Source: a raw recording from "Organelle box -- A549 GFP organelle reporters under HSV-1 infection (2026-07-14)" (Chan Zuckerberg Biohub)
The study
Live A549 human lung adenocarcinoma cells, each well carrying one GFP-tagged organelle marker, are left uninfected or infected with mCherry-tagged herpes simplex virus 1 (HSV-1) at MOI 3 and imaged on a spinning-disk confocal every 3 h.

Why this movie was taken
It is one uninfected control field (well B5), one of 18 control fields for this marker, to set beside 32 infected fields (wells C5, D5). Fields of one well may overlap and are not independent replicates. Four panels show the same field: top left, GFP-PNPLA2, a lipid droplet marker (maximum projection, which may not span the whole cell depth); top right, label-free phase, one plane; bottom left, the virus's mCherry channel, one plane, with no virus added here; bottom right, Hoechst (DNA), one plane. Seven frames, at 0, 3, 6, 9, 12, 15 and 18 h after virus was added to the infected wells; 0.351 µm per pixel. Contrast is fixed, with gamma 0.7 on fluorescence; the brightest parts can saturate. Bleaching, drift and focus are uncorrected. Cells can move, divide or detach unseen between frames.

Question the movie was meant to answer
Without infection, what do the PNPLA2 signal, the cells and their nuclei look like over 18 h, and do they change?

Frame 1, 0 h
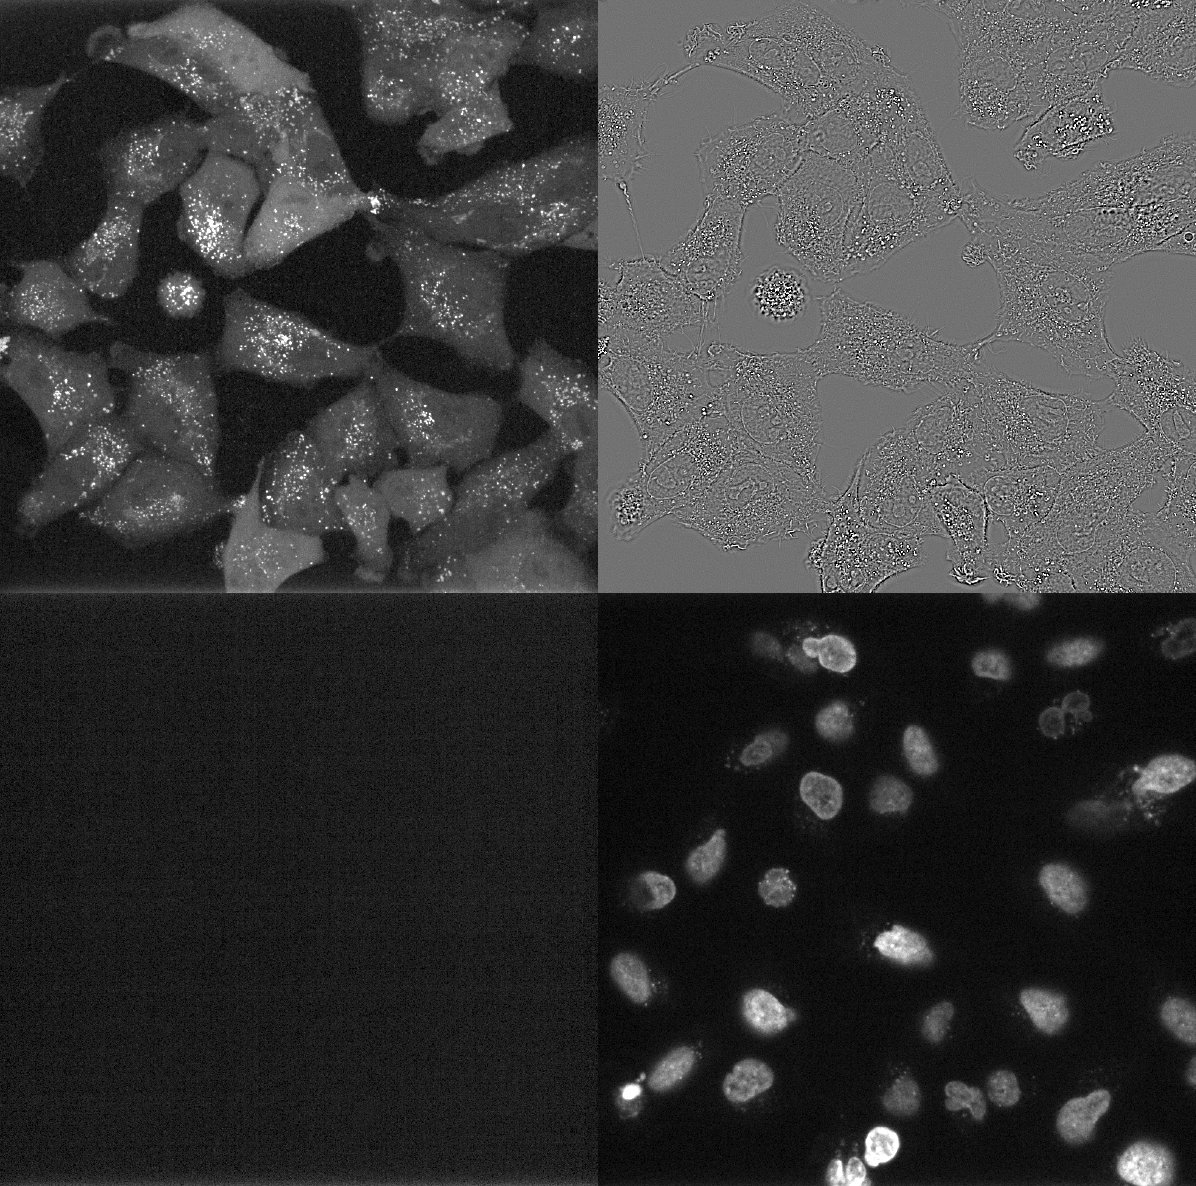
These A549 cells, a lung adenocarcinoma line with alveolar type II-like features, store neutral lipid in droplets budded from the ER. PNPLA2 (ATGL) is the lipase that cuts the first fatty acid from stored triglyceride. In other work it moves between ER or cytosolic pools and droplet surfaces, where ABHD5 activates it and G0S2 restrains it. GFP-PNPLA2 therefore reports where the enzyme sits, not how fast lipolysis runs or how much fat is stored. This uninfected field sets the baseline of droplet pattern, movement, division and death against which HSV-1 effects can be judged.

At 0 h most cells are spread and adherent, in loose islands with open substrate between them. Each carries many PNPLA2 puncta, often clustered beside the nucleus, over a diffuse pool that varies from cell to cell, probably reflecting expression and cell thickness. Most nuclei are interphase ovals, but some are lobed or paired with smaller DNA bodies, suggesting the population already has abnormal nuclei. One cell has rounded up, packed with puncta; its DNA is patchy with no clear metaphase plate, so early mitosis or loss of adhesion both remain possible. A small, intensely Hoechst-bright body near the lower-left island is probably a dying cell's condensed chromatin. No mCherry signal rises above background, as expected without virus.

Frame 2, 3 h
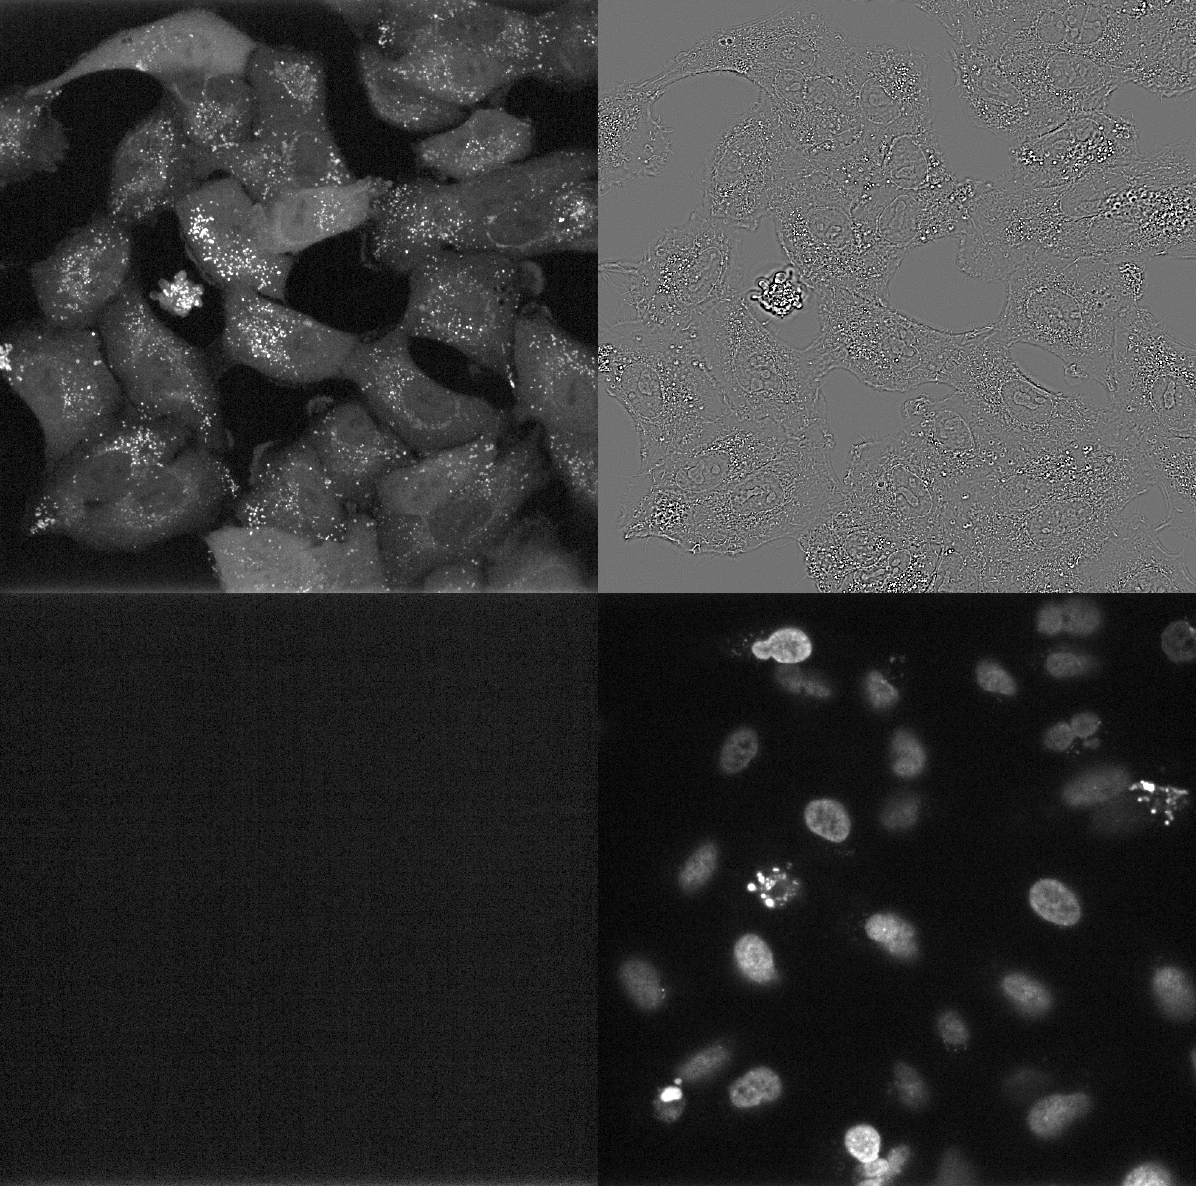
The rounded cell has died, most likely by apoptosis. It stayed in place while its surface broke into blebs, and its DNA went from a patchy mass to dense, separate beads. This favours a dying cell over the early mitosis considered at 0 h. The PNPLA2 signal stays bright in the shrunken body, probably because its contents are packed together, so this need not mean more lipase or fat. Near the right edge, within or over a still-spread cell that was already granule-rich at 0 h, faint DNA specks beside a nucleus have given way to a cluster of dense fragments. It could be another fragmented nucleus or debris already engulfed and now in the Hoechst plane; 3 h sampling cannot say which.

The survivors crawl and spread, closing several gaps between islands, and most nuclei remain interphase ovals. Their PNPLA2 puncta persist but are rearranged, more coarsely clustered in one central cell. Across the field the diffuse pool and the number of bright puncta are each only about a tenth lower. mCherry remains at background, so this death occurs without detectable virus, part of the control's baseline.

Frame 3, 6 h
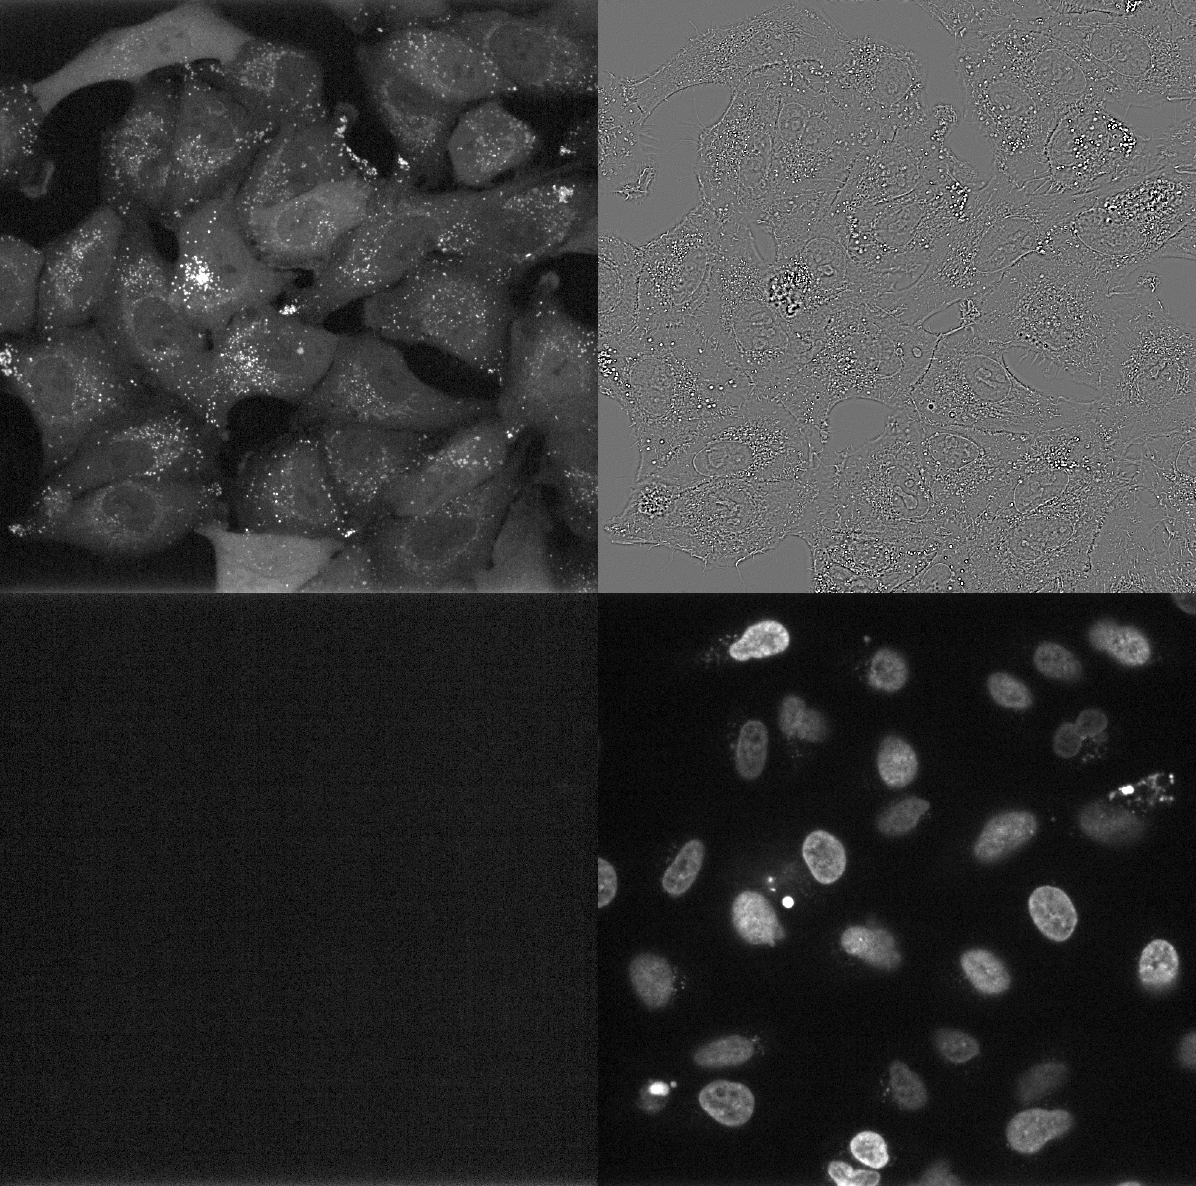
A neighbouring A549 cell has moved onto the dead cell's remains and has probably begun engulfing them. Its intact interphase nucleus now sits beside a compact mass of PNPLA2-bright granules, which is also a dense clump in phase, where there was open substrate around the corpse. The scattered chromatin beads are reduced to one dense ball and a few specks, which fits breakdown or packing, though others may lie outside the single Hoechst plane. Epithelial cells are known to clear apoptotic neighbours, but these views cannot separate uptake from crawling over the debris. The bright mass may combine corpse-derived GFP with the neighbour's own coarse puncta, so it is not evidence of new lipid storage.

The right-edge DNA fragments persist beside an intact nucleus, favouring debris in or on a living cell. Elsewhere the cells keep crawling and closing gaps. As they spread, their PNPLA2 signal weakens across the field: bright puncta are about a quarter fewer than at 0 h and the diffuse pool about a fifth dimmer. Puncta remain widespread, so the marker is fading or being diluted rather than leaving droplets altogether. No clear mitosis or mCherry signal appears.

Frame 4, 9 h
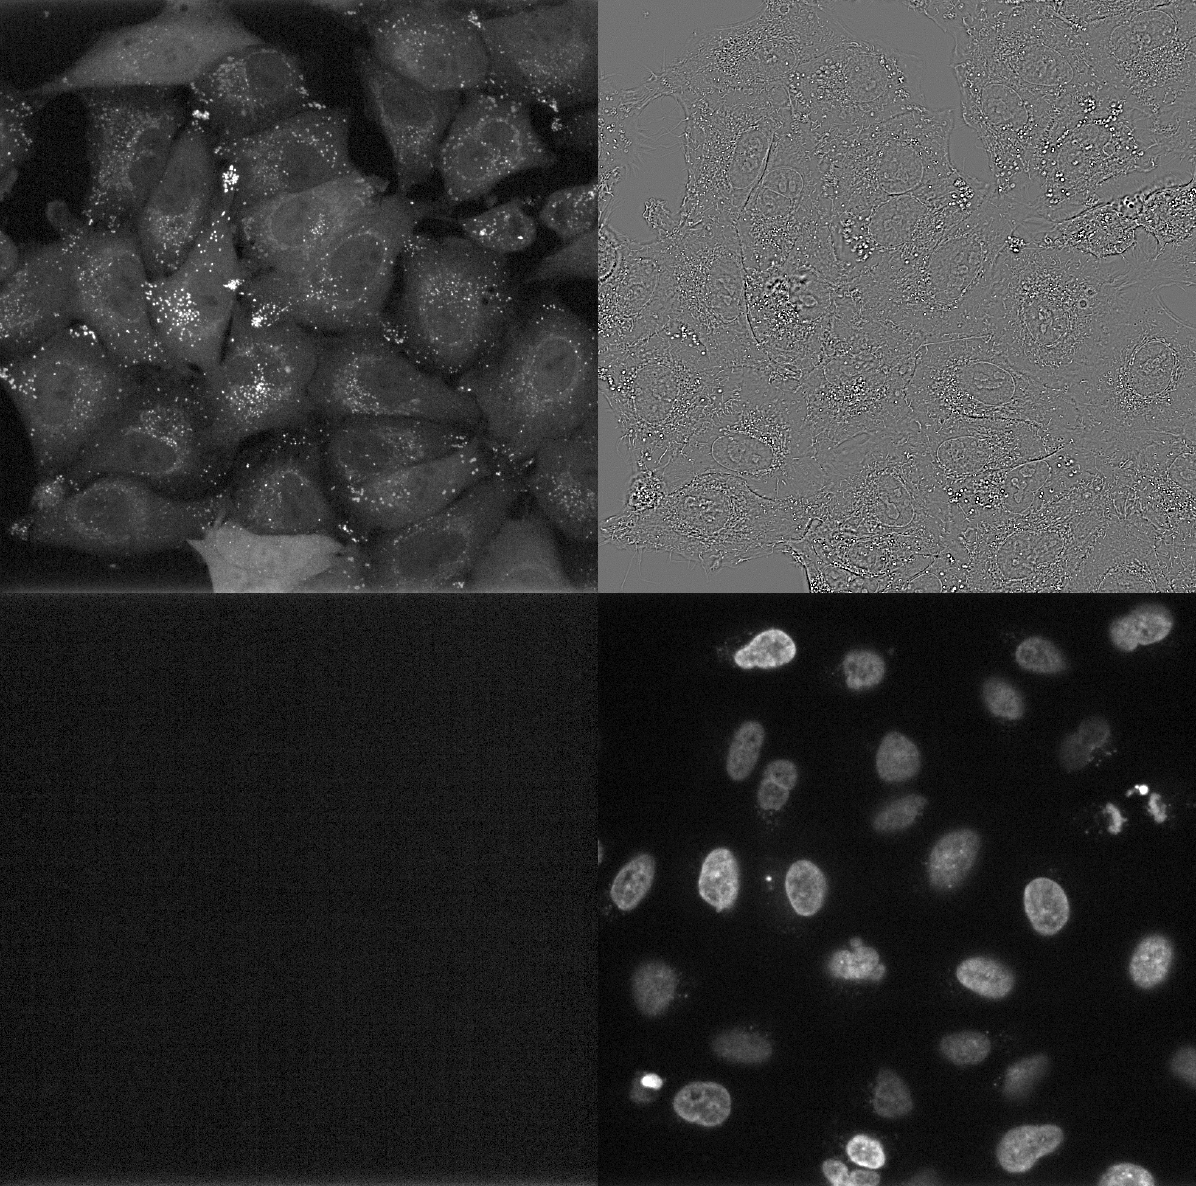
The right-edge cell is dividing, the first clear mitosis in this field. At 6 h it had one dim interphase nucleus; now two compact, ragged chromatin plates about 15 µm apart face each other, and PNPLA2 and phase show two small, contracted cell bodies with a narrow gap between them. This fits telophase with cytokinesis well advanced. Both daughters carry PNPLA2 puncta, so the marked structures were shared out, though one frame cannot show how evenly. Dense DNA debris persists beside the separating plates, so the cell entered division while carrying or touching it, strengthening the idea that it lay in or on a living cell. A cell cut off by the left edge has also rounded up and may be in mitosis.

In the presumed engulfing cell, the PNPLA2-bright mass has loosened into separate granules and the dense DNA ball is reduced to a small speck, consistent with corpse digestion or movement out of plane. One central nucleus has become strongly lobed without condensing, and its cell remains spread. Puncta persist, but across the field the diffuse pool is about a quarter dimmer and bright puncta over a third fewer than at 0 h. Total PNPLA2 signal has fallen much less, about a tenth, while cells cover more substrate, so dilution by spreading probably contributes beside any bleaching. mCherry stays at background.

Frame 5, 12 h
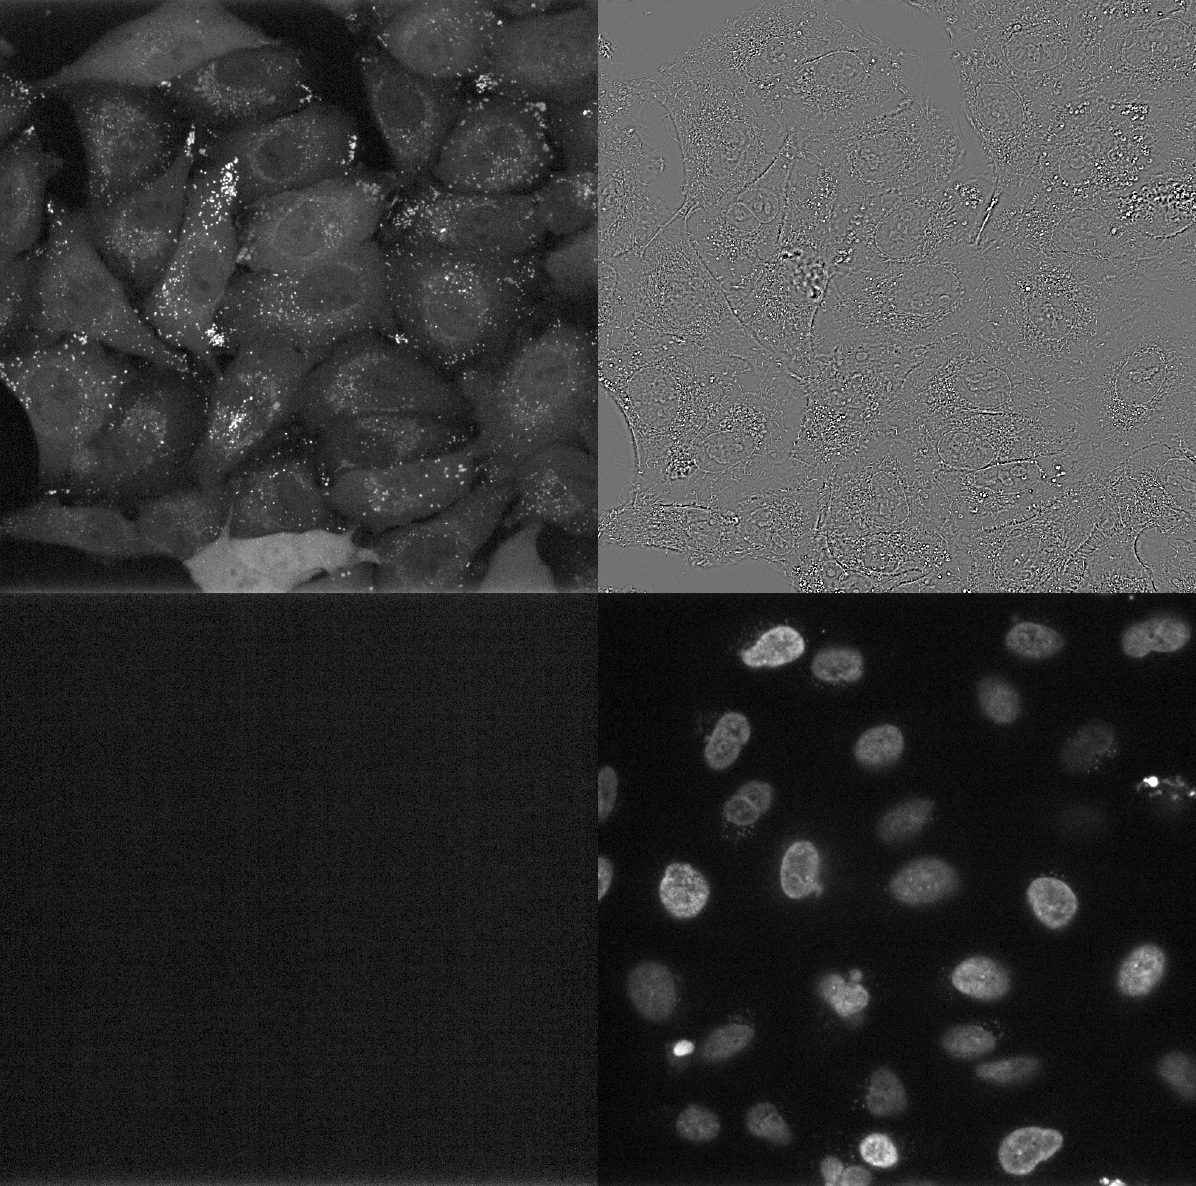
The right-edge daughter cells have left mitosis and re-spread. Their compact plates have decondensed into faint, smooth nuclei, dimmer than the parent's at 6 h, so probably lying partly outside the Hoechst plane. Both kept PNPLA2 puncta, and the dense DNA debris now lies with the outer daughter, so it was not shared equally.

A second cell, at the lower left, has probably divided unseen between frames: its large bilobed nucleus is replaced by two smaller ovals in two adjoining PNPLA2-positive cells. Two nuclei now sit at the left edge where a cell had rounded up, suggesting a further division. Farther in, one nucleus has become round with coarse, granular chromatin, perhaps preparing for mitosis. The dense DNA body at the lower left has shifted next to a neighbour's nucleus, with its granular phase clump, so it is being carried or pushed by living cells.

In the presumed engulfing cell, the last DNA speck is no longer seen, but a vesicular phase mass persists near its nucleus and coarse puncta gather toward the ends of its elongated body, which fits ongoing corpse processing. The central nucleus stays lobed and uncondensed, favouring a lasting shape abnormality over mitosis. Elsewhere the earlier dimming has levelled off since 9 h, with bright puncta and the diffuse pool almost unchanged. mCherry stays at background.

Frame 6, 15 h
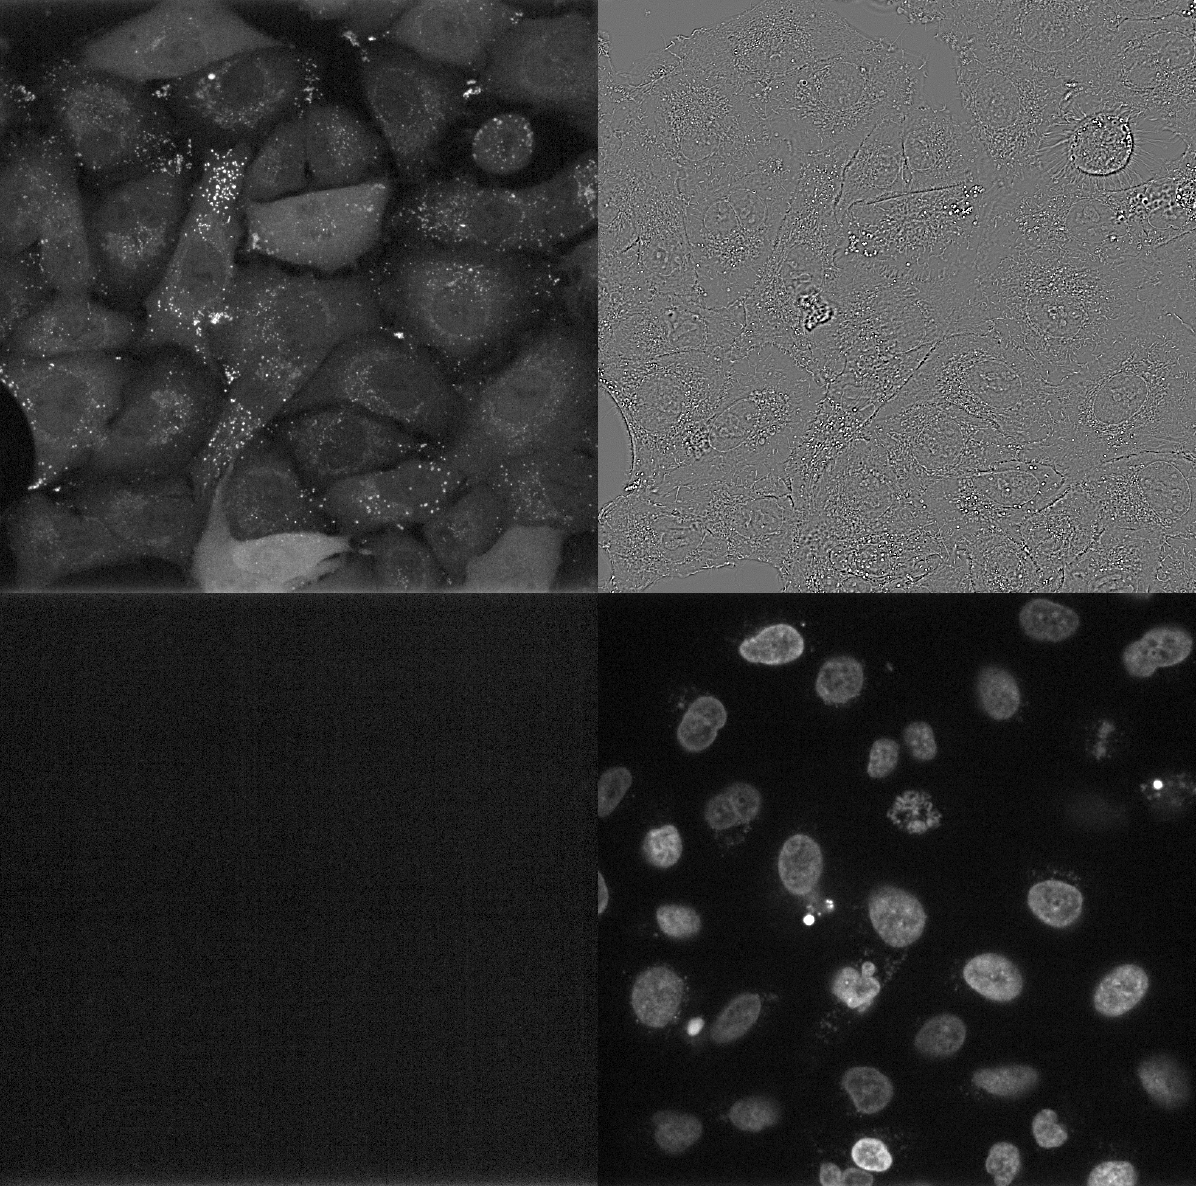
Several cells are dividing in this uninfected field. In the upper right, a cell has rounded up, tethered by radiating retraction fibres, and its dim, lobed interphase nucleus has become a narrow, edge-on chromatin plate, which fits metaphase. Its PNPLA2 puncta persist, scattered through the rounded body. A central cell's chromatin has condensed into threads within a still nucleus-sized outline, fitting late prophase or early prometaphase. Its diffuse PNPLA2 is only about a tenth brighter than at 12 h, but now fills the cell evenly out to crisp, retracted edges, and the ring around the nucleus is lost. That fits nuclear-envelope breakdown letting the diffuse pool mix, rather than a burst of lipase production.

Just above it, two small nuclei in adjoining cells replace one larger nucleus. Similar replacements at the left and lower right suggest two more unseen divisions. This clustering could be chance or partial synchrony. Bright puncta are about a quarter fewer than at 12 h across the field, so the fading has resumed.

Dense DNA has reappeared in the presumed engulfing cell beside a compact phase mass, so its absence at 12 h did not mean digestion was complete; it had probably left the Hoechst plane. mCherry stays at background.

